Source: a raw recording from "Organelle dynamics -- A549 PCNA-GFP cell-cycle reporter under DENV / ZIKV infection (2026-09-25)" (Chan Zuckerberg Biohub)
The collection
Live A549 human lung adenocarcinoma cells, endogenously tagged with PCNA-GFP, were left uninfected (well C2) or infected with dengue (C3) or Zika virus (C4) at MOI 5, 33 fields per condition, to record cell-cycle state and cell appearance during infection. Seeding was 70,000 cells per well. Imaging was in 3D on the mantis label-free and light-sheet microscope.

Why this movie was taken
It is one of the 33 dengue fields, not chosen for what it shows, and may be uneventful. Left panel: PCNA-GFP fluorescence (white), a reporter of DNA replication foci in S phase. Right panel: label-free phase of the same field, one plane. No channel reports which cells are infected. 91 frames, 30 min apart, from 3 to 48 h after infection; virus was added before filming. 0.227 µm per pixel. The fluorescence is a projection that may not span the cells' whole depth, shown with gamma 0.55 and fixed contrast; the brightest parts can saturate. Bleaching, drift and focus are uncorrected. Fields of one well can overlap, so they are not independent replicates.

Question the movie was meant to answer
In a dengue-exposed culture, do PCNA-GFP pattern and level, cell division, cell shape and cell survival change over time, and if so when and in which cells?

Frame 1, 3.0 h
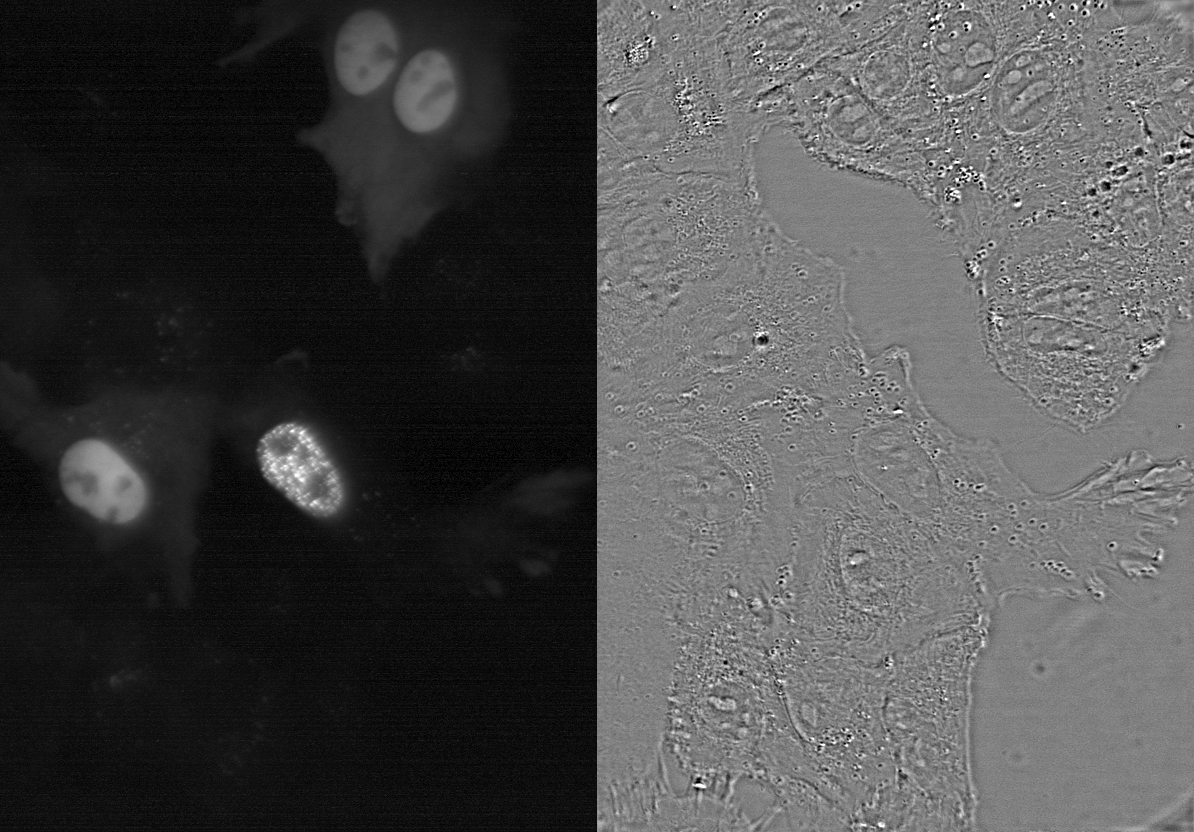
These A549 lung epithelial cells form a spread, flat sheet with cell-free gaps, and they carry GFP on their own PCNA, the sliding clamp that holds DNA polymerase on its template. Clamps concentrate at replication sites during S phase, so the nucleus turns from smooth to punctate. Dengue, an RNA virus, copies its genome on ER membranes in the cytoplasm, and in other work entry and first translation fill the opening hours. The experiment asks whether exposure later alters cycling, shape or survival, though nothing here marks which cells are infected.

At 3 h the sheet looks healthy: cells are flat and attached, with ruffled edges bordering the gaps, and none is rounded for mitosis or visibly dying. One nucleus is replicating DNA, its PCNA gathered into many fine foci throughout the nucleoplasm but not in the nucleoli, which fits early to mid S phase. Three others hold diffuse PCNA with dark nucleoli, so they are in G1 or G2, which this pattern cannot separate. Two of these lie side by side within one patch of faint cytoplasmic signal, either recent sisters or a binucleate cell. Many nuclei visible in phase show almost no PCNA-GFP; they are probably untagged or low-expressing, possibly quiescent, so only a minority can report cell-cycle state.

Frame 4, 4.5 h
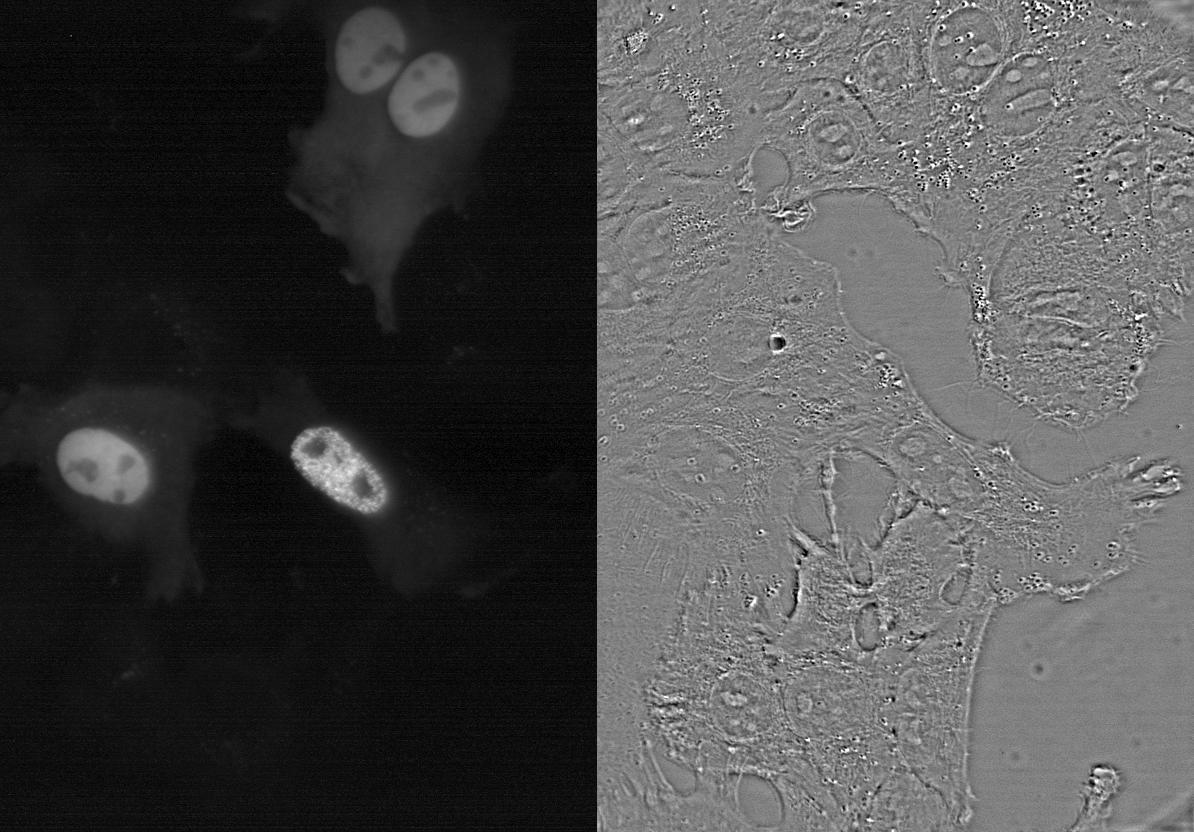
The replicating cell is still copying its DNA. Between 3 and 4.5 h its PCNA foci shift from distinct bright dots to a finer, denser speckle, and the nucleoli stand out as sharper dark voids. This probably reflects turnover of replication sites within early to mid S phase, though a focus shift could contribute. Its nucleus also elongates and moves toward the gap. The other three PCNA-positive nuclei stay diffuse, so none has entered S phase.

Below the replicating nucleus, a cell without detectable PCNA-GFP pulls away from its neighbours. Its nucleus and nucleoli become hard to see in phase, slits open along its borders by 4 h, and these widen into holes by 4.5 h. That could be early mitotic rounding or simple contraction. Direct dengue damage is less likely this soon.

Cells at the upper end of the gap meet across it, pinching off a small pocket, so ordinary migration continues.

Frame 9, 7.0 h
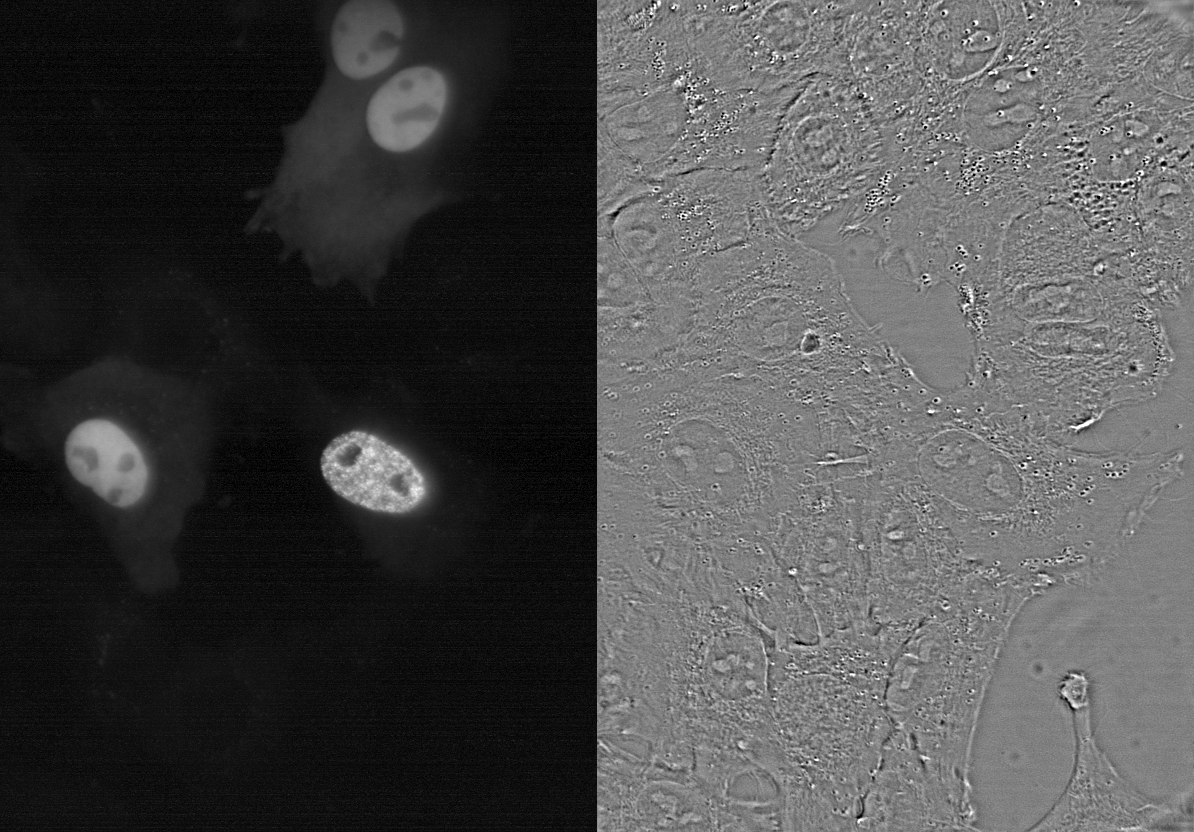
The cell whose retraction was ambiguous at 4.5 h has almost certainly divided. The holes around it mostly close by 5 h as a new border crosses it, and by 5.5 h two nuclei with nucleoli flank that border. This fits cytokinesis, nuclear reassembly and daughter respreading, so virus exposure did not block this division. It also shows that at least one cell with undetectable PCNA-GFP was cycling, which weakens my suggestion of quiescence. Just below the daughters, a neighbour's nucleus fades from phase while its borders sharpen by 7 h, possibly another mitotic entry.

The replicating nucleus enlarges and stays finely speckled, without the few large foci known from late S phase, so synthesis continues. The other three PCNA-positive nuclei remain diffuse.

The cell patch containing two nuclei draws in its narrow tail and spreads a broad lamella into the upper gap, while cells farther along meet across it. Migration and adhesion therefore remain active, with no obvious death.

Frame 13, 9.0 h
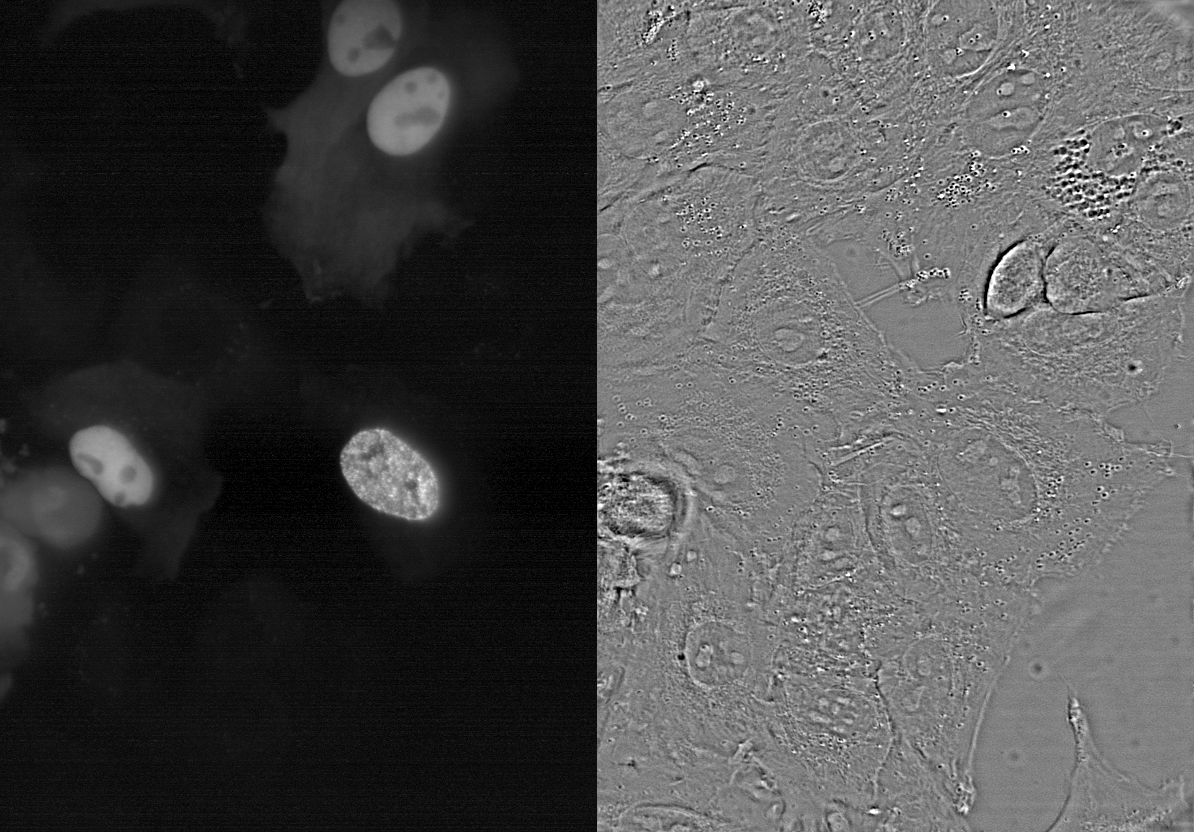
Three cells complete or near completion of division within two hours, so mitosis still runs at normal speed in this exposed culture. The neighbour suspected at 7 h was indeed entering mitosis: it rounds on retraction fibres by 7.5 h, splits into two blebbing daughters by 8 h, and these respread with visible nucleoli by 9 h. One of two adjacent nuclei beside the gap follows, rounding at 8.5 h and cleaving by 9 h.

The third, a PCNA-GFP cell at the left edge, has uniform signal at 8.5 h, as expected after nuclear-envelope breakdown. By 9 h two bodies with brighter centres suggest PCNA re-entering daughter nuclei.

The replicating nucleus enlarges and its nucleolar voids become smaller and less distinct as speckle encroaches, possibly mid S progression. Diffuse nuclei stay unchanged.

An upper cell builds a dense perinuclear cluster of round vesicles or droplets. Infection is one possibility, but vacuolation or lipid storage unrelated to virus could explain it. No cell is clearly dying.

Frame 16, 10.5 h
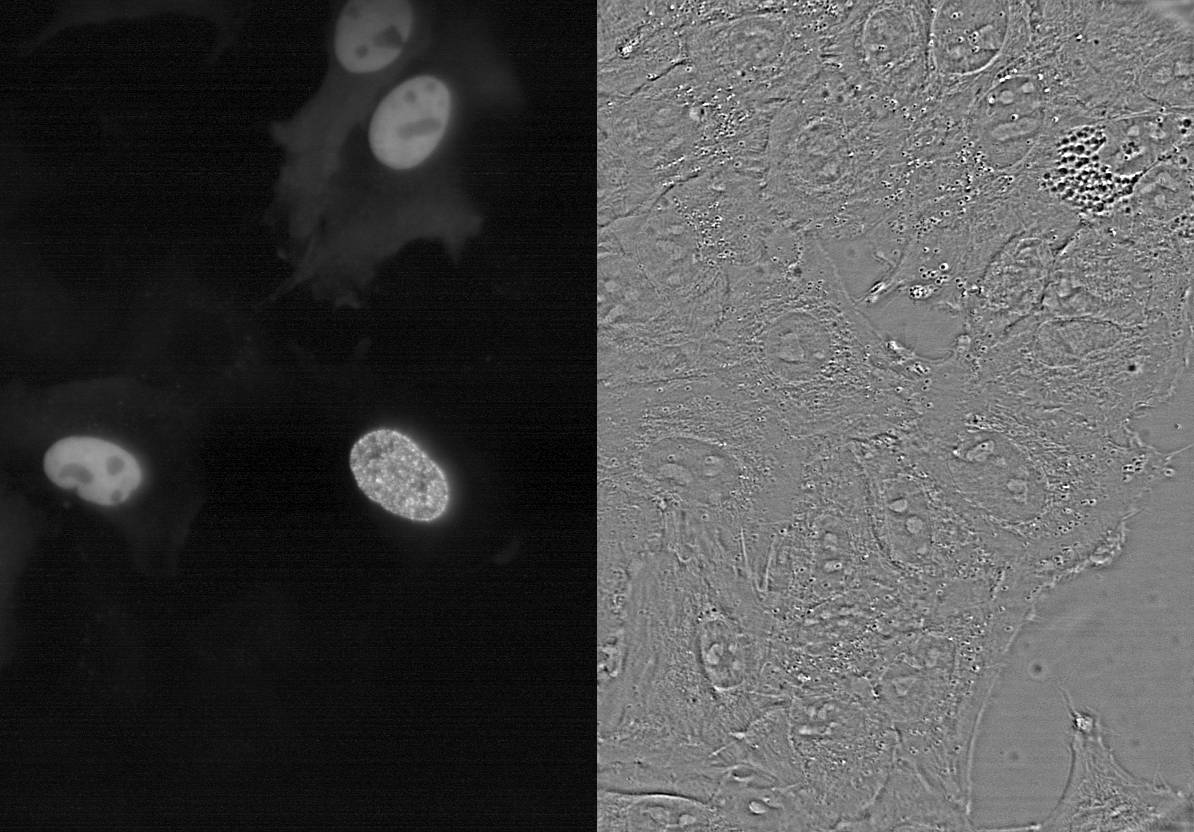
The replicating cell appears to be moving from early into mid S phase. By 10.5 h its PCNA foci line the nuclear rim as a beaded outline while fine speckle persists inside, and in other cells peripheral and perinucleolar heterochromatin replicates at about this stage. The shift is gradual, so the boundary is approximate. The three diffuse nuclei show no foci; the left one turns and becomes notched beside a nucleolus, probably under mechanical load as its surroundings rearrange.

The pair that cleaved beside the gap flattens by 9.5 h and has readable nuclei by 10.5 h, so mitotic exit and re-adhesion are intact. The left-edge PCNA daughters leave only faint, spread signal at the border after 9 h, consistent with flattening and moving out of view, but their nuclei cannot be followed.

The upper cell's vesicle cluster becomes coarser, suggesting swelling or fusion; neighbours do not share it, and its link to dengue remains unproven. No cell dies.

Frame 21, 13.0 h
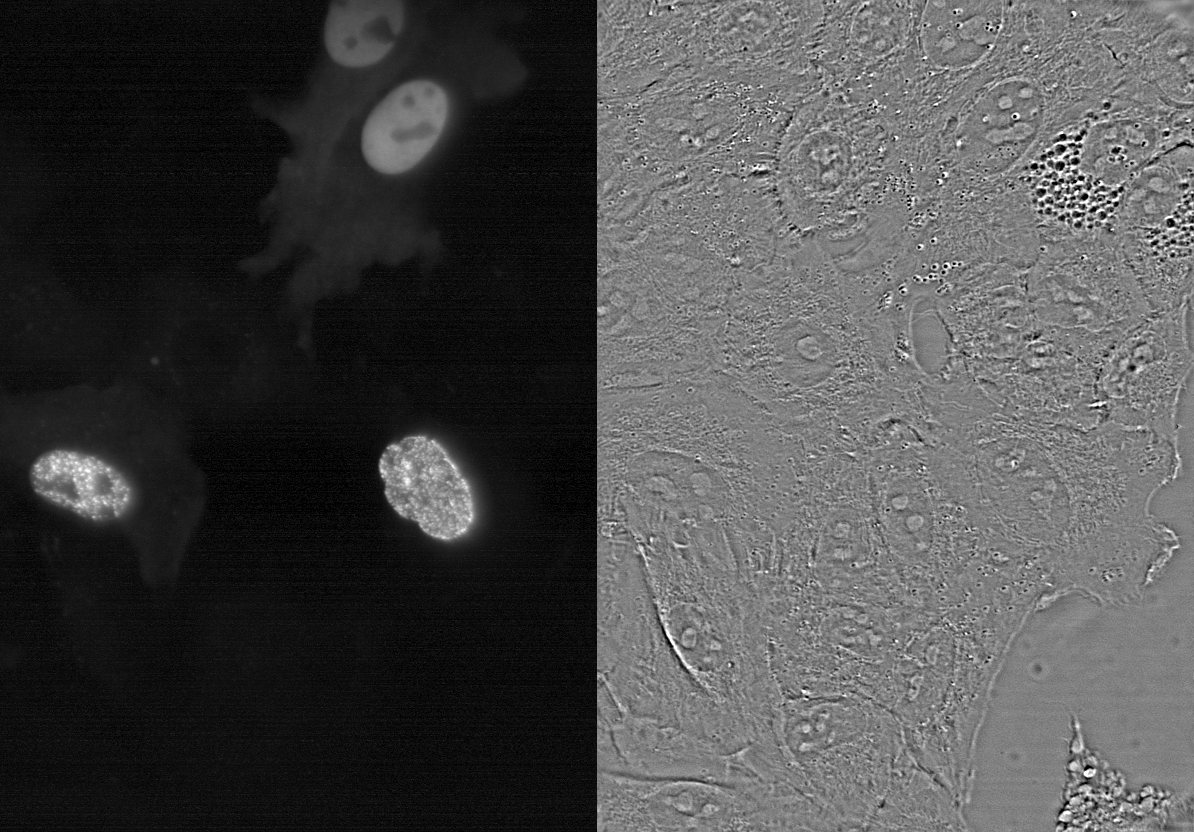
The left PCNA-positive cell has entered S phase, which shows it was in G1 rather than G2. Its PCNA is diffuse through 12.5 h, then by 13 h is gathered into many bright foci outside the nucleoli, as expected when clamps load at newly fired origins. Exposure to virus therefore has not blocked G1/S here. The older replicating nucleus, now ten hours in, keeps its rim foci, gains coarser internal clusters and becomes notched, consistent with mid S. The upper pair stays diffuse.

Near the closing pocket, a cell without detectable PCNA-GFP rounds at 11.5 h, cleaves by 12 h and respreads by 13 h.

The isolated cell in the lower gap narrows, retracts largely from view by 12.5 h, then reappears as a blebbing mass. That could be early death or post-mitotic blebbing.

The vesicle cluster expands, and a second one now enlarges beside the adjacent nucleus, so it may no longer be confined to one cell.

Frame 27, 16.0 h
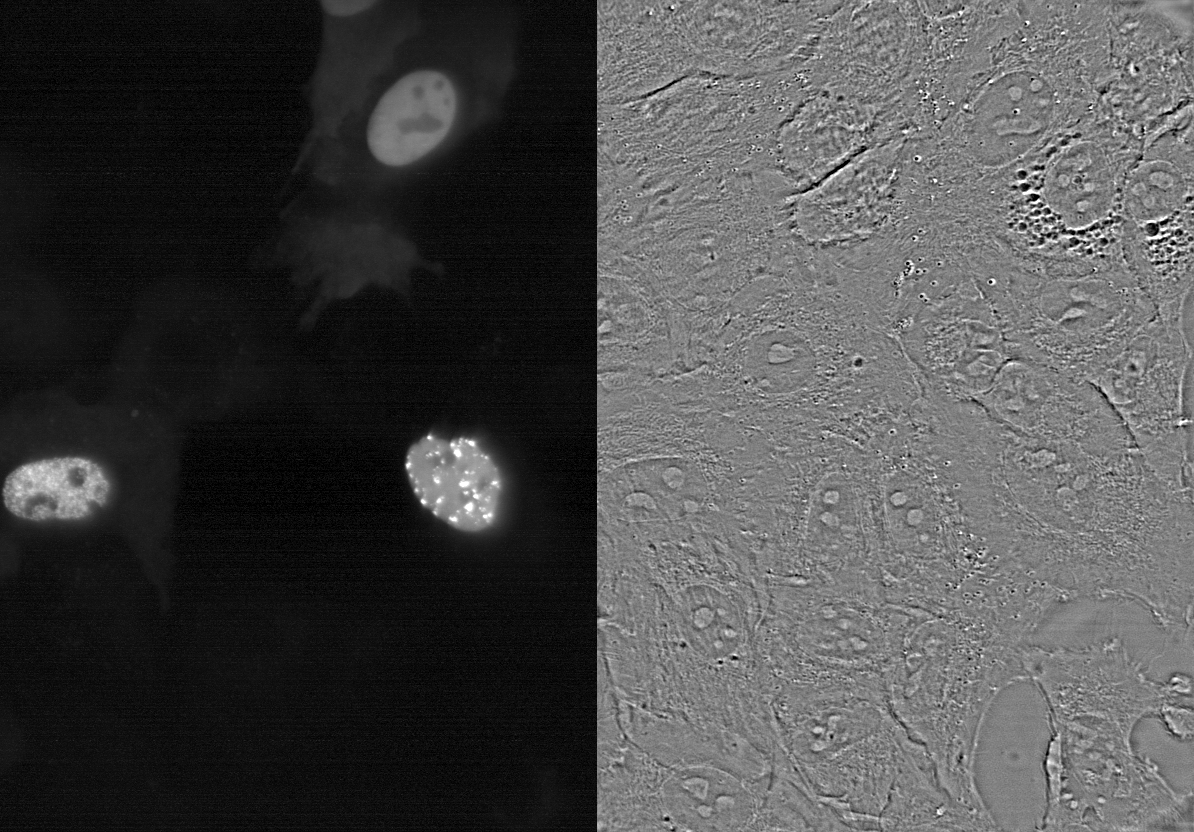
The long-replicating cell enters late S phase, so its replication program runs on despite virus exposure. Its PCNA foci coarsen from about 14.5 h, and by 16 h a few large, bright foci remain at the rim and inside over a smooth nucleoplasmic pool. Probably most forks have finished and released their clamps, leaving clustered late-replicating heterochromatin. S phase has lasted at least 13 h here. The left cell's bright early foci give way to finer speckle, repeating what the first nucleus did at 3 to 4.5 h and making a focus shift a less likely cause. The upper nucleus still in view stays diffuse.

An upper cell without detectable PCNA-GFP rounds by 14.5 h, cleaves by 15 h and respreads by 16 h.

The blebbing cell in the gap was not dying: it extends, attaches across the gap and flattens with a readable nucleus by 16 h. Post-mitotic recovery is possible, though its division was not seen.

The first vesicle cluster thins into a perinuclear ring, so vacuolation is not simply progressive.

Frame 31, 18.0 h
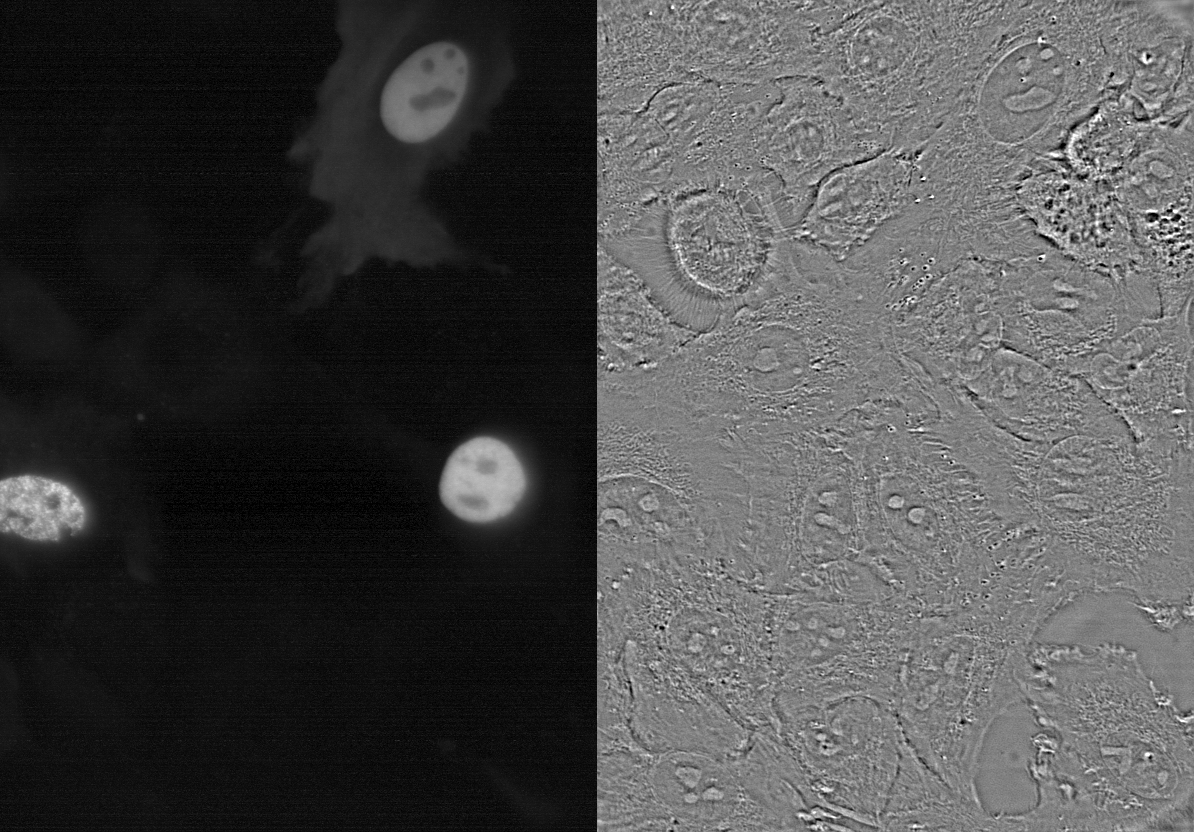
The long-replicating cell finishes S phase and enters G2. Its large late foci, prominent at 16 h, are gone by 16.5 h, leaving brighter, diffuse PCNA around clear nucleoli. In other cells ATAD5 unloads clamps as the last forks finish, so released PCNA probably joins the soluble pool. Diffuse signal persists through 18 h as the nucleus rounds; intact nucleoli argue that mitosis has not begun. S phase therefore lasted at least 13 h, its start unseen, and virus exposure did not prevent its completion.

The left cell remains in S phase with dense, slightly patchier speckle, while the upper nucleus stays diffuse.

The first vesicle-rich cell loses nuclear detail and sharpens its borders by 17.5 h, then is cleft into two granular masses by 18 h. This is probably division with vesicles shared between daughters, though contraction remains possible. Another cell rounds on radial fibres at 18 h, probably entering mitosis. The gap-bridging cell keeps spreading, so adhesion remains active.

